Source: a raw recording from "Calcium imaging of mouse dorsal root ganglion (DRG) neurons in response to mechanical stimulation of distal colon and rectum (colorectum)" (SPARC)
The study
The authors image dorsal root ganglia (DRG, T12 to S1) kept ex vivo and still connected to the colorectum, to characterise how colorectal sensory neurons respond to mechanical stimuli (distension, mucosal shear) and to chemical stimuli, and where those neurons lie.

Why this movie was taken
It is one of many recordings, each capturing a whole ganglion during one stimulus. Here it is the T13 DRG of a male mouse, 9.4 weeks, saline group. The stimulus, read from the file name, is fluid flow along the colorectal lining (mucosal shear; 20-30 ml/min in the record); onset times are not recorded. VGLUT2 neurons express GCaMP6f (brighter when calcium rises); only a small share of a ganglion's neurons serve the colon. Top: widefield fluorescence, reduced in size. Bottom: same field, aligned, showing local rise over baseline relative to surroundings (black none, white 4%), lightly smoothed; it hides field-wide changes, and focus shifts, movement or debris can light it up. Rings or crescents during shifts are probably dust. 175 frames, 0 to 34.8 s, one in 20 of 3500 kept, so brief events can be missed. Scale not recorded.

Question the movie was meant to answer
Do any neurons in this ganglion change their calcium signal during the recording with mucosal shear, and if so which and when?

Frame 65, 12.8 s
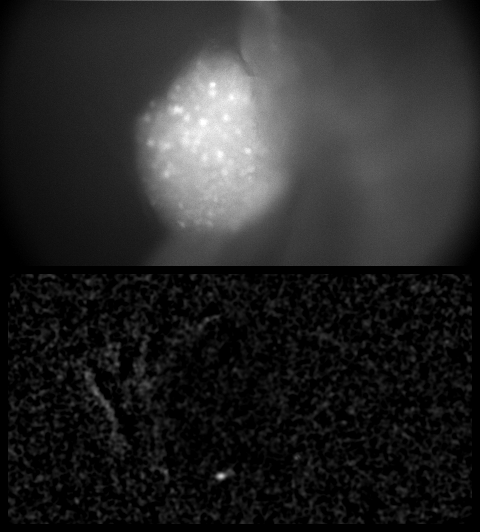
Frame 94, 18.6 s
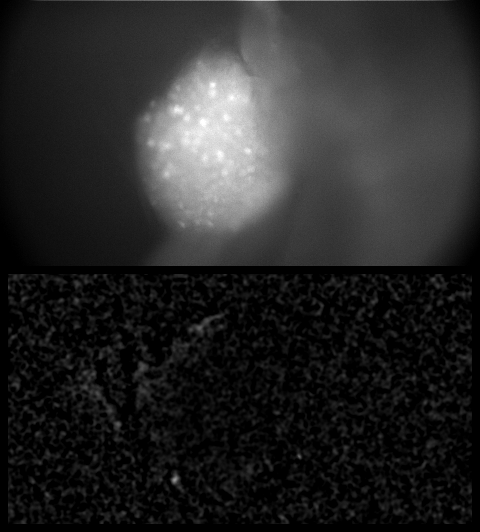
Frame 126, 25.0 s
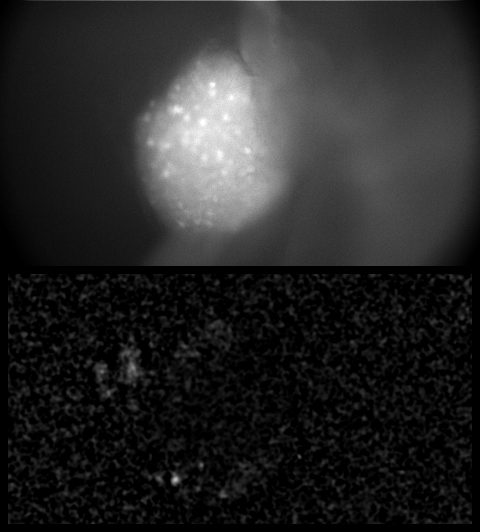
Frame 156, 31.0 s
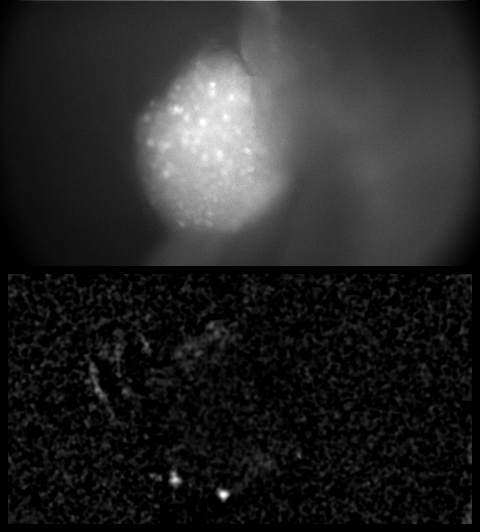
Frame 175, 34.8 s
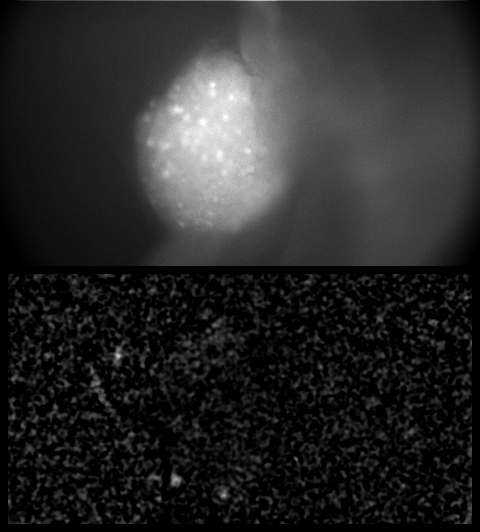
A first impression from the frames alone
Edge neuron switches from isolated transients to sustained bouts about 2 s after the rhythmic tug ends. Seen: until about 27.5 s this soma gives only brief 2-3% transients. The tug stops by about 26.6 s. From 28.6 s the cell climbs in steps and stays high, with peaks near 30-31, 32.4-33.0 and 33.8-34.0 s, to the end of the recording. Established: stacked GCaMP6f rises mean calcium enters before the earlier load is cleared, so firing is repeated. Inference: if the tug tracks flow, the change of firing mode could be an off-response (rebound on unloading), a delayed epithelial or chemical signal, or intrinsic bursting with bouts 1.5 s or more apart. It happens while the tissue is almost still, so movement is a poor explanation. It occurs only once, so the link to the tug's end may be chance.

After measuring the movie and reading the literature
One sensory neuron fires a late burst cluster
One nerve cell at the edge of a mouse sensory ganglion really does go from rare single calcium blips to repeated firing in the last six seconds of one recording, but this was seen once, in one cell, and nothing measured shows that the end of the tissue's rhythmic tugging caused it.

Missing first: there are no flow times, no repeats and no stimulus-free recording of this field, so the cause of what follows is untested.

The brightening itself is real. In one neuron at the broad, lower edge of this T13 ganglion, re-measured from the upper panel against its surroundings, transients of 2-3% occur at 0.8, 5.8, 9.2, 15.2, 23.4 and 25.0 s. The cell is flat at 26.6-28.4 s, then climbs in steps from 28.6 s to peaks of 6-8%, staying above 2.4% until 34 s. None of 345 control positions shows a bout as strong. The 0.75 Hz tug has stopped and only about 0.1 pixel of drift remains.

Could processing have made it? The lower panel is smoothed in time and clipped at 4%, but the steps appear in the unsmoothed upper panel, in odd and even frames separately, and with three choices of surroundings. Keeping one frame in twenty cannot create a six-second rise, but it prevents counting spikes and can hide brief events earlier on. The early transients are less secure: the detector also fires at control positions while the tissue moves, and the 5.8 s event coincides with the largest tug.

Repeated firing is the natural reading. In this preparation one spike gives a transient of about 1.3 s, firing above 0.5 Hz lifts the baseline, and shear-evoked spiking is usually below 2 Hz (PMC7991386). I infer six to ten spikes in six seconds, ordinary low-rate firing.

The proposed cause is weak. Two events at 23.4 and 25.0 s precede the end of the tug. Six of 12 events fall after 26.6 s (p = 0.04 for that split), but the split was chosen from the data, and allowing for any window the clustering is not significant (p = 0.14-0.28). The tug is not shown to be flow: the stimulus is valve-gated, while the tug slows gradually, which I read as tissue contraction. In the one other movie of this field the same soma is active with no tug, so it does not need one to fire. Against my reading, it shows no comparable bout there, and its events are not significantly clustered, so clustered ongoing firing is not demonstrated either.

Ongoing firing and a late evoked response remain inseparable. The L5 shear movie has motion steps near 5, 16 and 27 s, making a late pulse conceivable, though in another mouse. I give an off-response about 8%. The nearest paper opened, PMC7991386, covers this kind of signal; only the timing, in one cell once, is left as new.

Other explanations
1. Ongoing or intrinsic irregular firing (about 43%). FOR: irregular events in both movies of the field. AGAINST: no stimulus-free recording; the bout is unmatched in the other movie.
2. Evoked by a late shear or valve pulse (about 37%). FOR: the cell is active during the distension protocol, so it may serve the colon; the L5 shear movie has motion steps near 4.6-6, 16-18 and 27-29 s. AGAINST: other mouse and date; no onset log; no clear motion step at 28 s here.
3. Off-response to the end of flow or tug (about 8%). FOR: order in time, p = 0.04 for the split at 26.6 s. AGAINST: one occurrence; events at 23.4 and 25.0 s come earlier; scan p 0.14-0.28; the tug is not shown to be flow, as the stimulus is a valve-gated hydrostatic column while the tug lengthens gradually from 1.2 to 2.4 s per cycle, which suggests tissue contraction; no muscle relaxant appears in the Krebs recipe read.
4. Delayed epithelial or chemical signal (about 5%): untested.
5. Motion, focus or dust (about 3%). AGAINST: 0 of 345 positions match it; no dark partner spot. Neighbours B and C are tug-locked with a dark patch between them and may be partly motion.

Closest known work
Nearest: PMC7991386 (opened): same preparation, stimulus and indicator; low-rate shear-evoked firing and stacking transients are the same kind of signal. What is left as new is only the timing after the tug in 1 cell, once. PMC6513768 (opened): L5-S1 version, 27-s recordings at 100 frames/s; single spikes usually above 3%, return in 1-2 s, summation above 0.5 Hz; no off-response in the passages read. PMC11017743 (opened in part): imaging of spontaneous DRG firing in vivo in inflammatory models; same idea, other ganglion and condition. PMC3791392 (opened in part): stretch-activated transients in rectal afferent endings; no off-response in the passages read. PMC12140901 (search abstract only): clustered firing of neighbouring neurons in injured DRG; here only one soma.

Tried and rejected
First trace at the wrong panel offset, corrected in a check. Non-negative deconvolution with a free offset gave meaningless spikes; replaced by AR(1) innovations. Matching A in lyr1_1 and lyr2: registration correlation 0.12-0.14, not possible. Tug phase of the early events: 0.35 to 2.77 rad, too few events to test. My own earlier claim that A fires clusters in the distension movie: not significant, withdrawn. Searches for off-response or afterdischarge in gut afferents: no direct match.

